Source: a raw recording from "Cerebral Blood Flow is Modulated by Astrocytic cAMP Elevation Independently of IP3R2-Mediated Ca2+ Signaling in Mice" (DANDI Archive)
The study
The authors ask whether raising cAMP in mouse cortical astrocytes changes blood vessel diameter, and whether this needs calcium release through the IP3 receptor type 2. AAV delivers bPAC, a bacterial enzyme that makes cAMP under blue light, to astrocytes. Comparisons include control mice, IP3R2 knockouts, startle and whisker stimulation.

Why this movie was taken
It is one of many recordings, unselected and possibly uneventful. A male C57BL/6j bPAC mouse, 10 weeks old, under ketamine-xylazine, is filmed from above over somatosensory cortex with a one-photon macroscope. Left: fluorescence of a red astrocytic calcium indicator (brighter when calcium rises); vessels are dark, single cells are not resolved. Right: smoothed change from the first 14 s (mid-grey none, white brighter, black dimmer; range ±50.9%). Blood volume, movement and bleaching also alter brightness; none was corrected. A 25 ms blue pulse is expected at about 14 s, a time taken from the study's other recordings, not stored or clearly visible here. The clip is an excerpt (raw frames 255-704 of 1600, 5 Hz), three frames averaged into each, 0.6 s apart, 0-89.4 s. Contrast is fixed; spatial scale unknown; orientation may be rotated or mirrored.

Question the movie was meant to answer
Does the astrocyte calcium indicator signal or the appearance of vessels change after the expected blue-light pulse, and if so when, where and in which direction?

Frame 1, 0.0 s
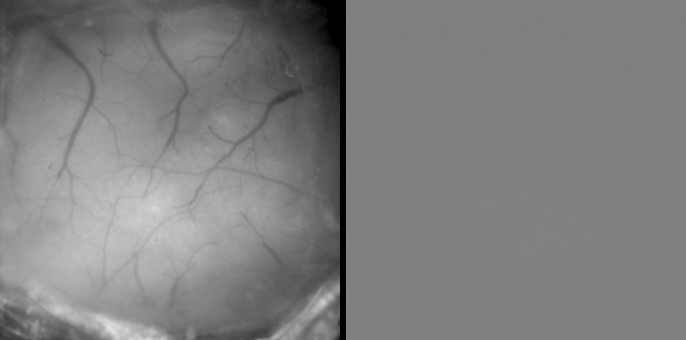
Astrocytes in the upper somatosensory cortex fill the tissue between the pial vessels and wrap endfeet around the arterioles that dive inward and the capillaries beyond. Their pooled red calcium indicator gives the diffuse glow. Haemoglobin absorbs light, so the branching surface arteries and veins stand out as dark trees, though this frame alone does not securely tell one from the other.

From other work, astrocytes release calcium from the endoplasmic reticulum mainly through IP3R2, often when noradrenaline arrives, and can influence arteriolar smooth muscle. Here bPAC should bypass the receptors: blue light makes it convert ATP to cAMP inside the astrocytes. The test is whether cAMP alone raises calcium or changes vessel calibre. Ketamine-xylazine probably keeps spontaneous astrocyte activity low, since xylazine suppresses noradrenaline release.

The astrocyte network is now at its resting level, before the expected pulse: the change map is almost uniformly mid-grey, so no region departs noticeably from its own baseline average. The stronger glow in the central and lower cortex probably reflects uneven expression or illumination rather than higher calcium. The vessels are filled and sharply outlined, giving a reference for later calibre, but one frame cannot show tone or flow.

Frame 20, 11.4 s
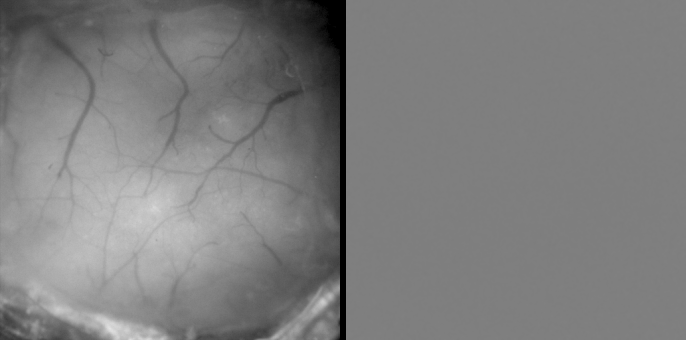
The astrocyte population holds close to its resting calcium level through these 11.4 s, and no spontaneous regional rise or wave appears: the change map stays within about 0.5% of mid-grey. The signal does slip very slowly, by roughly 1% over this stretch in the central and lower cortex, as slight bleaching or slow drift would cause. Small local events in single astrocytes or their fine processes could still be occurring, because this view pools many cells and would average them away. The quiet fits the expected suppression of noradrenergic drive under ketamine-xylazine, but does not prove it.

The pial vessels keep their course and width, so the smooth muscle of the arterioles shows no obvious shift in tone. Slow oscillations in calibre, known from other work, could be too small to see here. The mottled look of the wide trunk near the lateral margin is constant, so it gives no evidence of changing red-cell flow.

The expected pulse is still about 3 s away, so this stability gives a usable reference for judging any later response, provided that slow loss is allowed for.

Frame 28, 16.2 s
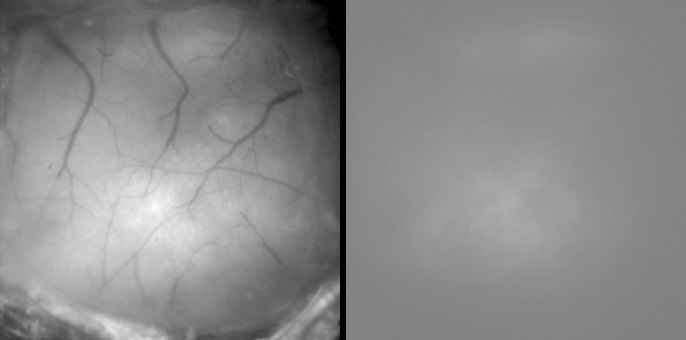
The astrocyte population is now raising its calcium, probably in response to cAMP made by bPAC. The indicator stays at baseline through 14.4 s, brightens faintly by 15.6 s and clearly by 16.2 s, strongest in the central and lower cortex with a weaker band near the upper margin. Both regions emerge together without a travelling front, so many astrocytes probably respond in parallel rather than passing a wave from cell to cell. The patchiness may follow bPAC or indicator expression, or how much blue light reaches the cells.

The delay of about a second after the expected pulse, and the continuing climb, suit an enzyme-driven cascade better than an instant optical effect of light on the indicator. cAMP might act through PKA or Epac to promote store release, but this movie cannot test IP3R2. Arousal-evoked noradrenaline remains possible.

The pial vessels keep their width and position, so movement or an obvious calibre change does not explain the rise.

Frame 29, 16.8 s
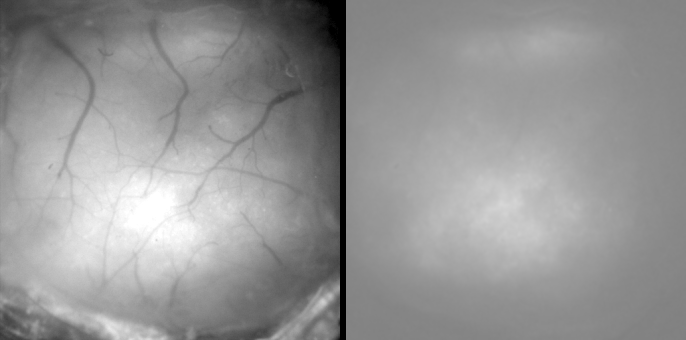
The astrocytes' calcium rise is accelerating: in 0.6 s the increase over baseline roughly doubles in the central and lower cortex, and the weaker band near the upper margin climbs with it. The surrounding tissue also brightens slightly, partly perhaps through scattered light. The gain builds on the patches already active at 16.2 s, with no front moving outward, which supports parallel activation over cell-to-cell spread.

A slow start followed by a steep climb would suit calcium-induced release from the endoplasmic reticulum, where calcium helps open more IP3 receptors, or simply more cells crossing threshold within the pooled signal. Both are guesses; the indicator reports calcium, not cAMP or its source.

The pial vessels keep their visible width. A faint darker line along the central vessel in the change map probably means its indicator-free lumen brightens less than the tissue beside it, so it is not good evidence of dilation.

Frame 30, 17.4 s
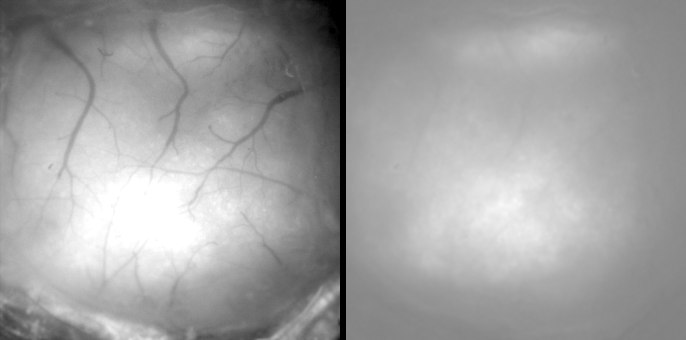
The astrocytes' calcium is still climbing steeply, now to roughly 45% above baseline in the most responsive central and lower cortex, from about 30% one frame earlier. The gain is similar to that of the previous interval, so the rise no longer looks clearly accelerating. Calcium release, or recruitment of more cells, still outpaces pumping back into stores and out of the cell. The same mottled patches strengthen in place, and the upper band and intervening cortex rise with them, which fits a broad population response graded by expression or light dose; scattered fluorescence may add to the weaker areas.

If endfeet share this rise, they could release vasoactive signals such as prostaglandins or potassium, as in other work, but no arteriolar response is evident yet. The larger pial vessels keep their width. Fine vessels over the brightest cortex disappear because the display saturates there, so their loss should not be read as constriction.

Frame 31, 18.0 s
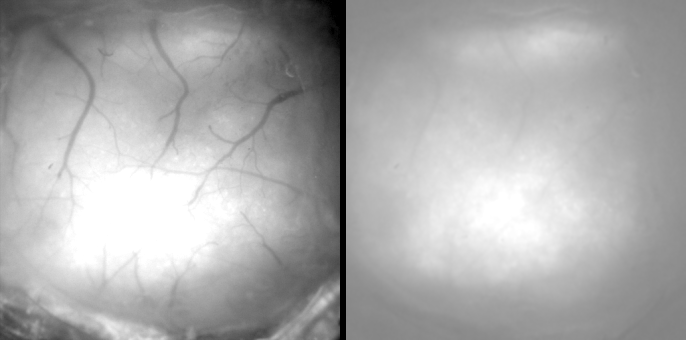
The astrocytes' calcium is still rising across the imaged cortex, about 4 s after the expected pulse. The most responsive central cortex now reaches or exceeds the map's limit of about 51% above baseline, so its true peak and any slowing there are hidden. Around that core, unsaturated tissue keeps brightening and the zone toward the upper band fills in. The same mottled patches strengthen in place, so the larger bright area probably reflects weaker responders climbing, plus scattered light, rather than a wave spreading outward. A 25 ms pulse followed by seconds of rise suggests that cAMP, or the signalling it starts, outlasts the light; cAMP itself is not seen.

The main pial vessels keep their visible width. Their courses now show more clearly as darker lines in the change map, as expected when the astrocytes around an indicator-free lumen brighten more. Slight dilation or added blood volume could contribute, but neither is demonstrated.

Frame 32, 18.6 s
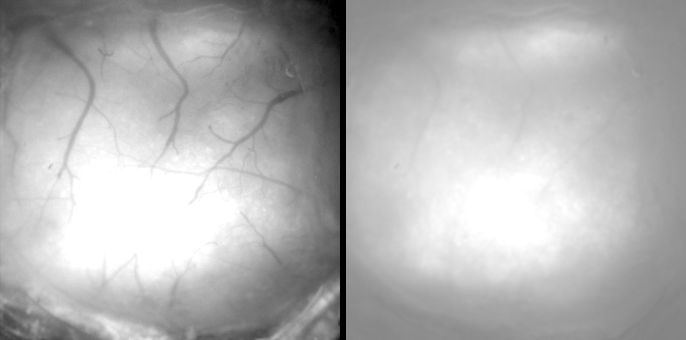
The astrocytes are still gaining calcium about 4.6 s after the expected pulse, so release or entry continues to outpace clearance, but the margin is narrowing. The cortex that remains within the map's range gains about 5 percentage points in this 0.6 s, against about 6-7 in the interval before. The upper band gains about 4-5 points, much like other cortex of similar brightness, so the slowing is shared and is not peculiar to that band. The part of the central cortex above the map's limit of about 51% has grown nearly fourfold, which probably reflects neighbouring astrocytes crossing a display threshold as they climb together, rather than a calcium wave; slowing in the core itself is hidden.

Three pial vessels now stand out more clearly as darker lines in the change map, yet they remain above baseline, probably because light from surrounding astrocytes scatters over them. A dilating arteriole should darken the tissue just outside its former wall; no such margin is resolved, and the main trunks keep their width to within about 1%. Any vascular response is therefore small, later or hidden by the calcium signal.

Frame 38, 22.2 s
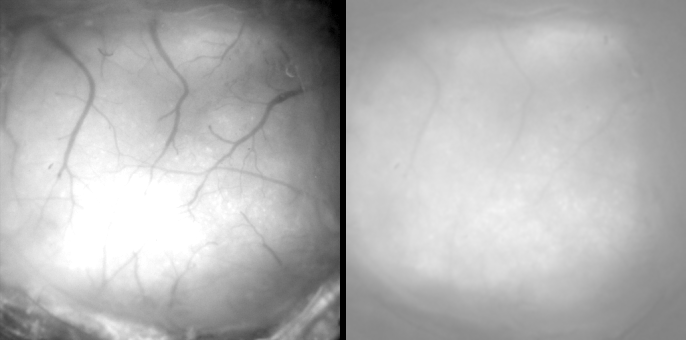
The astrocytes' calcium has peaked and is now falling over most of the cortex, so clearance outpaces release or entry. The core's area above the map's limit is largest around 19.2-19.8 s, about 5-6 s after the expected pulse, then shrinks and is gone by 22.2 s, though calcium there stays well above baseline. SERCA pumps refilling the stores, plasma-membrane extrusion and calcium's own inhibition of IP3 receptors could all contribute.

The upper band and the cortex between it and the core fade as well, ending slightly below their 18.6 s level. Only the weakly responding outer margins are brighter than at 18.6 s, most clearly beside the long trunk, by about 3-5 percentage points. They crest at about 20.4 s, 0.6-1 s after the core, so weaker responders rise and peak slightly later. The delay follows response strength more than distance from the core, and no front links the regions.

Fine vessels reappear at the core's edge as saturation recedes, supporting the earlier reading that they had not constricted. The three pial vessels form clearer dark lines in the map, but their trunks stay within about 1% of their resting width. Added blood absorbing light in finer vessels could still exaggerate the calcium fall.

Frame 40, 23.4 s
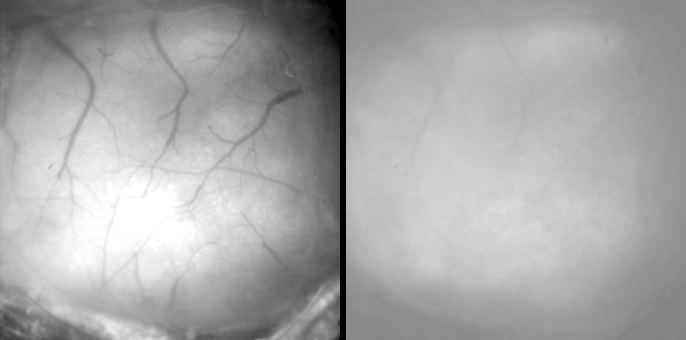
The astrocytes are now clearing calcium throughout the imaged cortex: in 1.2 s the central and lower core falls from roughly 40% above baseline to the low 30s, in two similar steps. The upper band and the cortex between it and the core continue down alongside it, and the weakly responding outer margins, which had crested last, now fall too, so no region is still gaining. The same mottled patches fade in place, with no receding front, suggesting that each astrocyte restores its own calcium in parallel. The fall is slower than the steep rise, as expected if pumping works against some continuing release or entry. Whether cAMP is also falling cannot be seen.

Fine vessels crossing the core reappear as the display saturation recedes, so this is not new filling or dilation. The main pial trunks keep their visible width. Added blood deeper in the tissue could still contribute to the dimming, and the movie cannot separate it from calcium clearance.

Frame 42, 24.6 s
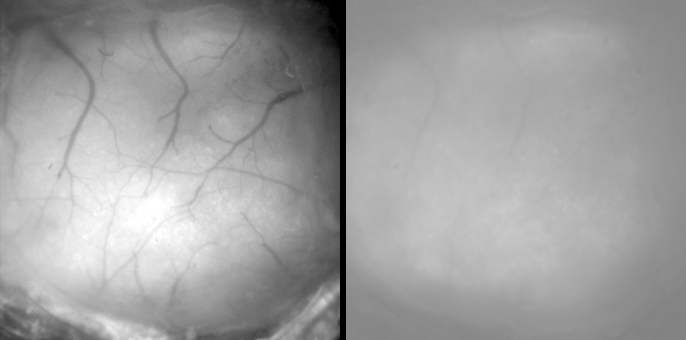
The astrocytes keep clearing calcium about 10-11 s after the expected pulse: the central and lower core falls from the low 30s to roughly 25% above baseline, in two steps of similar size. The upper band and the cortex between fade with it, and the difference between strong and weak responders shrinks. A shared fractional decay would do this, with pumps in each astrocyte removing calcium in proportion to its load. The small bright patches in the core dim in place, so there is still no sign of a retreating wave. No second rise interrupts the fall, so release or entry is probably waning, although cAMP may still be raised.

The three pial trunks keep their visible width, while their dark lines in the change map weaken as the surrounding calcium falls. This supports their origin mainly in calcium contrast rather than sustained dilation. Small calibre changes, or blood volume adding to the dimming, remain possible.

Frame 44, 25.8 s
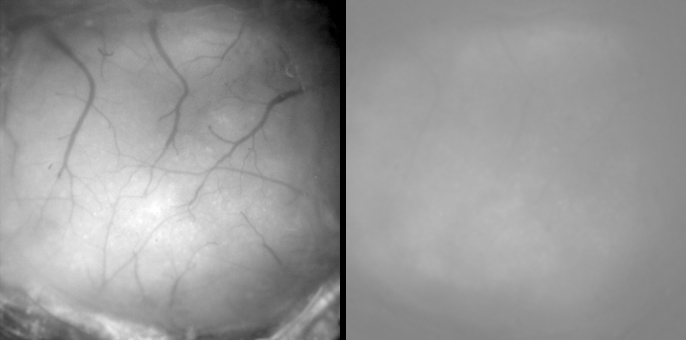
The astrocytes are still returning calcium toward rest, with no sign yet of a plateau: the central and lower core falls from about 25% to roughly 19% above baseline in two similar steps, and the upper band and the cortex between fade alongside it. The loss per 1.2 s has shrunk from about 7 percentage points just after 22.2 s to about 6 now, so removal slows as the remaining load falls. This supports clearance roughly proportional to the load, by pumps in each astrocyte. Waning release or entry, or absorption by added blood, may still shape the curve; the movie cannot separate these.

The core stays the most elevated and its small patches dim in place, so the cells that responded most still have the most calcium left to clear.

The pial trunks keep their visible width, and their dark lines in the change map are fading with the calcium signal, with no sustained calibre change evident about 12 s after the expected pulse.

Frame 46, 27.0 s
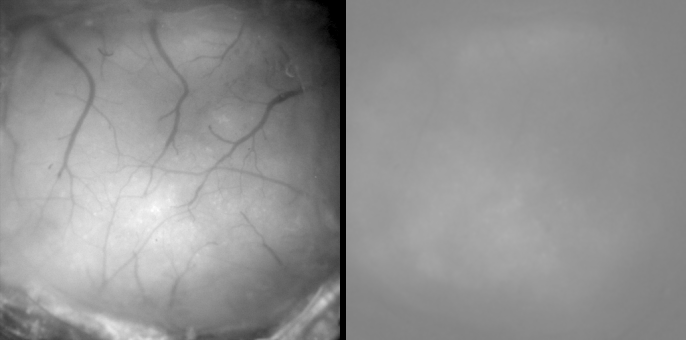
The astrocytes are still lowering their calcium, and the fall keeps slowing: the central and lower core drops from about 19% to roughly 14-15% above baseline in 1.2 s, a loss of 4-5 percentage points against about 6 in the previous interval. A loss that shrinks steadily as calcium nears rest fits pumps whose rate depends on the remaining load. Slight continuing release or entry would also slow the fall.

The upper band and the cortex between it and the core fade in parallel, leaving those weaker responders closer to rest. A few small patches in the core stay slightly brighter than their surroundings while dimming in place, with no new rise, so they probably mark the strongest responders finishing recovery.

The pial trunks keep their visible width about 13 s after the expected pulse. No region has fallen below baseline, so any dimming from added blood has not outweighed the remaining calcium signal.

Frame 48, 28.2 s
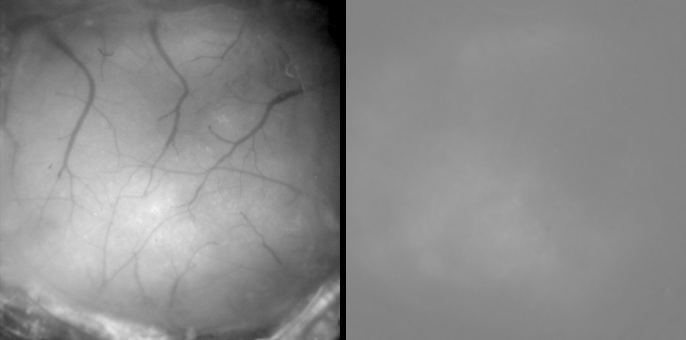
The astrocytes are in the slow tail of their recovery about 14 s after the expected pulse: the central and lower core falls from about 13-14% to roughly 10% above baseline, a smaller loss than in the preceding interval. This continued slowing supports clearance that depends on the remaining calcium load, though the indicator's own calcium unbinding and a little residual release or entry could also shape the tail.

The weaker responders between the core and the lateral margin are now close to rest, and the upper band is only faintly raised. The core's small patches dim in place without any renewed rise, so if cAMP is still elevated, it is not sustaining the large calcium response. That would fit desensitised release or partly emptied stores, but neither is measured here.

The pial trunks keep their visible width, and their lines have almost vanished from the change map, so no lasting calibre change emerges as the calcium contrast fades.

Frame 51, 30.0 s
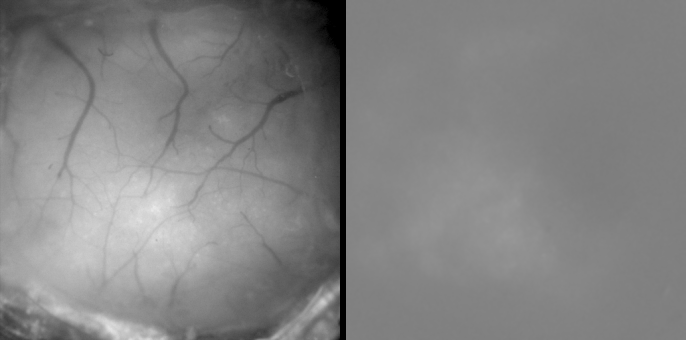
The astrocytes have almost finished restoring their resting calcium about 16 s after the expected pulse. The central and lower core eases from roughly 10% to about 6% above baseline over 1.8 s, slower again than in the preceding interval. This extends the slow tail and still suits pumps working on a shrinking load, although at such small amplitudes the indicator's own kinetics or slight residual release would look the same.

Recovery is uneven, and not simply by response strength. The core's patches persist in the same places, yet the flank of the core on the oblique trunk's side, which had risen by about 40-48%, is already at baseline, while equally responsive cortex on the opposite flank is still raised. Those astrocytes may clear calcium faster, or blood may be absorbing more light there. The upper band is barely raised, and no secondary rise appears.

The pial trunks keep their visible width. With calcium nearly back, added blood would now be easier to detect as dimming below baseline; only a trace is present on that early-recovering flank, so any delayed dilation remains undemonstrated.

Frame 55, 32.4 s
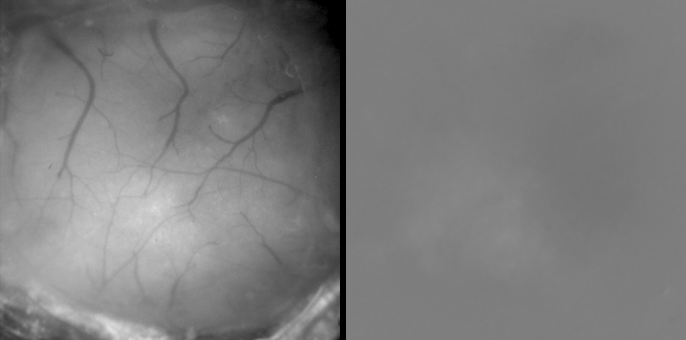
The astrocyte signal is crossing below its own baseline over most of the imaged cortex, while the core is only just back to rest. Over 2.4 s the core eases from about 6% to roughly 1% above baseline, with its brightest patches still 2-3% up. The upper band and the cortex between reach about 2% below, and the dip is deepest, about 4%, on the core's flank beside the oblique trunk, with a faint second patch in the upper band.

Both of those places responded strongly, so the early dip is not a matter of a weak calcium signal failing to mask it. Calcium there may be cleared faster or fall below rest as pumps stay active or stores are partly depleted. Added blood from delayed dilation of arterioles or capillaries could also absorb more light. Slow bleaching probably contributes a percent or so, since the signal was already slipping before the expected pulse and control mice given the same pulse dim slowly too. The movie cannot separate these.

The pial trunks show no dilation, so any added blood must lie in vessels too fine to resolve.

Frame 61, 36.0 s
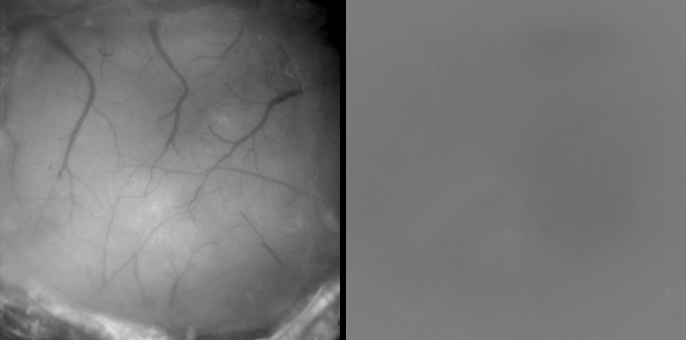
The astrocytes in the core have now lost the rest of their calcium elevation and passed below baseline: the core crosses its resting level at about 33.5 s and reaches roughly 4% below by 36.0 s. Its former bright patches remain only as the least dimmed cortex, 2-3% below. The flank beside the oblique trunk deepens to about 7% below, and the dim patch in the upper band, about 6% below, becomes more distinct. Steady deepening over several frames makes this more than flicker.

The tissue no longer simply settles at rest, so another process probably contributes: blood volume rising in small vessels, astrocyte calcium dipping below rest, or both. Bleaching adds something, but control mice have dimmed by only about 0.5-1.5% at this time, so it is unlikely to be the whole cause. Oxygenation changes could also contribute.

The courses of the pial trunks are now very faintly lighter than the tissue in the change map, by about half a percent, reversing their earlier contrast. That fits tissue dimming more than the indicator-free lumen. No trunk has dilated, though dilation of finer vessels cannot be excluded.

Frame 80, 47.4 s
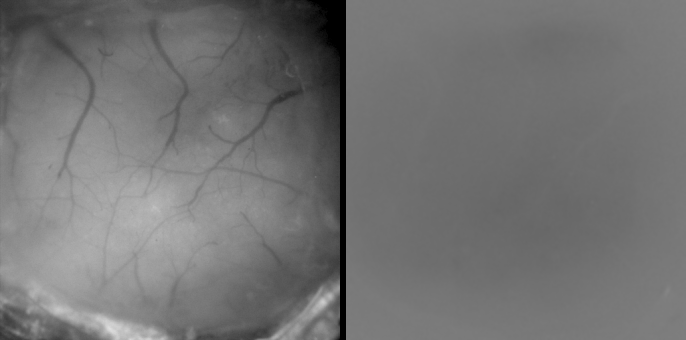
The astrocyte signal has sunk into a broad dip below its own baseline and then levelled off. The core keeps falling, from about 4% below at 36.0 s to 8% below by 42-44 s, and changes little by 47.4 s; the deepest spot, about 9% below, now lies near the centre. The core therefore ends deeper than the flank beside the oblique trunk, which dipped first but has stopped at about 7-9% below and may be easing slightly.

The settled depth now follows the size of the earlier response: cortex that rose most has sunk most. Stores emptied most where release was strongest, or pumps left more active there, would produce this, and so would extra blood recruited to the most active tissue. The match is not conclusive, because indicator expression and illumination are also highest centrally, and control mice, which show no calcium response, dim most there too. Their dimming is only about 1-2% by this time, so bleaching alone explains this depth and its levelling poorly.

The pial trunks show no dilation about 33 s after the expected pulse. Their faint lighter traces in the map persist, as expected if the surrounding tissue dims more than the lumen.

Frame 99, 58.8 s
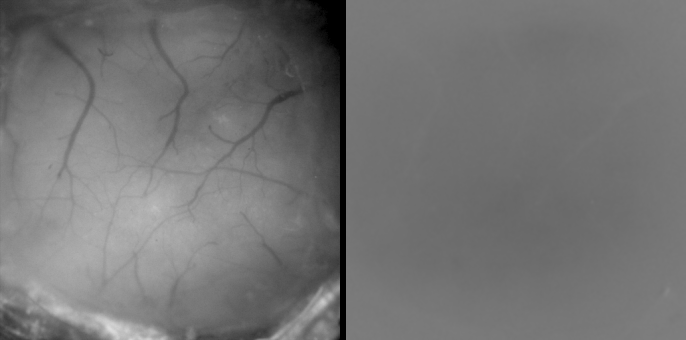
The astrocyte population stays in its shallow undershoot, with no second calcium rise. From 47.4 to 58.8 s the central and lower cortex remains about 8% below baseline, while the upper cortex eases by about 1 percentage point and its dim patch loses roughly half its contrast. A plateau lasting more than 11 s, with slight recovery in places, does not suit steady bleaching as the sole cause; control mice keep dimming over the same period. It suggests a new, slowly changing balance, probably either astrocyte calcium held below rest or extra blood in fine vessels absorbing light. The movie cannot choose between these.

The pial trunks show no dilation about 45 s after the expected pulse. The lighter traces along the long lateral trunk and the oblique trunk have gained about a tenth of a percentage point, while the central trunk's is unchanged. Stronger dimming of tissue than of lumen could produce them, but so could slight narrowing or less blood in the trunks. The apparent width of the first two is 1-2% below rest, a difference well under one picture element and too small to establish constriction. Changes in arterioles or capillaries too fine to resolve remain possible.

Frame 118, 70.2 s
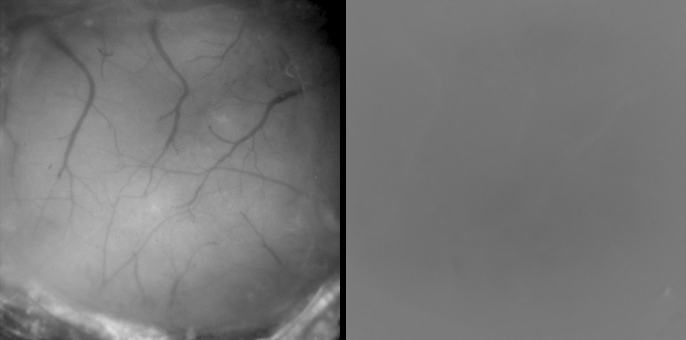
The astrocyte population remains below its baseline, but the undershoot is easing very slowly, with no second calcium rise. Between 58.8 and 70.2 s the central and lower cortex recovers by just under 1 percentage point, to about 7% below baseline, and the upper cortex by slightly more, so its dim patch becomes less distinct. The change is small but exceeds frame-to-frame variation. It argues further against bleaching alone, which would not reverse, and control mice given the same pulse go on dimming. Stores refilling, calcium returning toward rest, or extra blood leaving fine vessels would all fit.

The pial trunks show no dilation about 56 s after the expected pulse. Their faint lighter traces persist at the strength they had at 58.8 s, although the tissue beside them has recovered slightly. Tissue dimming alone would make the traces weaken with it, so slightly less absorption in the lumen, from fewer red cells, altered oxygenation or slight narrowing, may contribute. Similar but weaker lines form along the main trunk in control mice, so they need not follow the calcium response.

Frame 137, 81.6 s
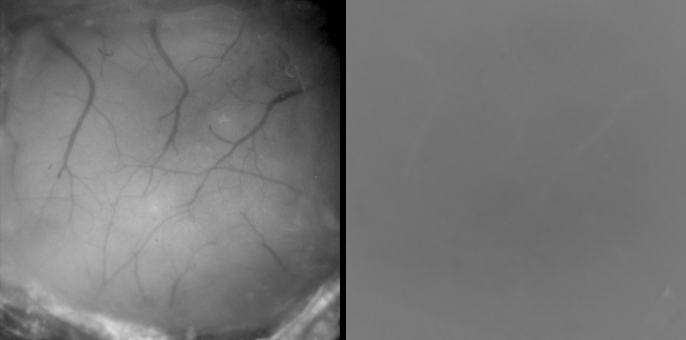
The astrocyte population stays in its shallow undershoot through 81.6 s, about 68 s after the expected pulse, with no second calcium rise. The central and lower cortex remains roughly 7-8% below baseline, so the slow easing before 70.2 s has not continued. The patch in the upper band no longer stands out from the cortex next to it, which removes one local difference left by the response. Calcium held below rest, extra blood in fine vessels and a bleaching component all remain possible.

The lighter traces along the long lateral trunk and the oblique trunk on the opposite side are slightly stronger by 78.0-81.6 s, by about a tenth of a percentage point, while the tissue beside them barely changes. These vessels may therefore absorb slightly less light than at baseline, as slight narrowing, fewer red cells or altered oxygenation would cause. The picture has shifted by far less than one picture element, so movement explains little. Similar but weaker lines appear in control mice, so part of the effect is not tied to astrocyte calcium. The two trunks' apparent width is about 2% below rest, too little to establish constriction, and sustained dilation is not seen.

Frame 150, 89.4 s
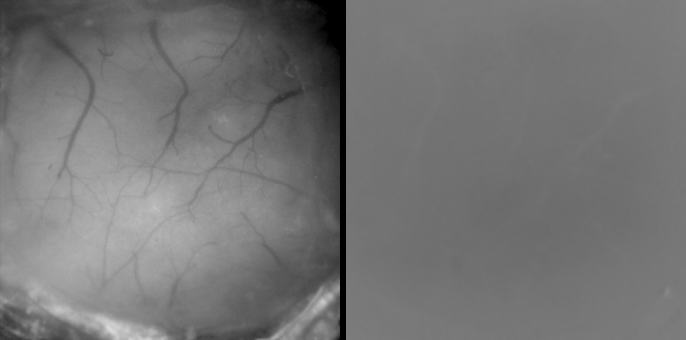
The astrocyte population ends the clip still below its own baseline, about 75 s after the expected pulse. The central and lower cortex stays about 7-8% down with no second calcium rise, so whatever maintains the undershoot, low astrocyte calcium, extra blood in fine vessels or some bleaching, has not reversed. Control mice end 2-3% down without any calcium rise, so bleaching or slow drift probably accounts for part of it.

All three pial trunks now carry a lighter trace, strongest along the long lateral and oblique trunks at about 0.9 percentage points and weaker along the central one. The traces are steady between frames and slightly stronger than at 81.6 s, while the tissue is flat. The lateral and oblique trunks measure about 2% narrower than at rest, a tenth of a picture element, and the central trunk is unchanged. Slightly less blood or slight narrowing is possible, but weaker lines in control mice show that such traces are not specific to this response.

Overall, this movie shows one large, broad calcium rise starting about 1-2 s after the expected pulse, peaking near 5-6 s and back at baseline by about 17-20 s, then a lasting shallow dimming. It shows no dilation of large trunks and does not establish constriction, nor does it identify IP3R2 as the source.

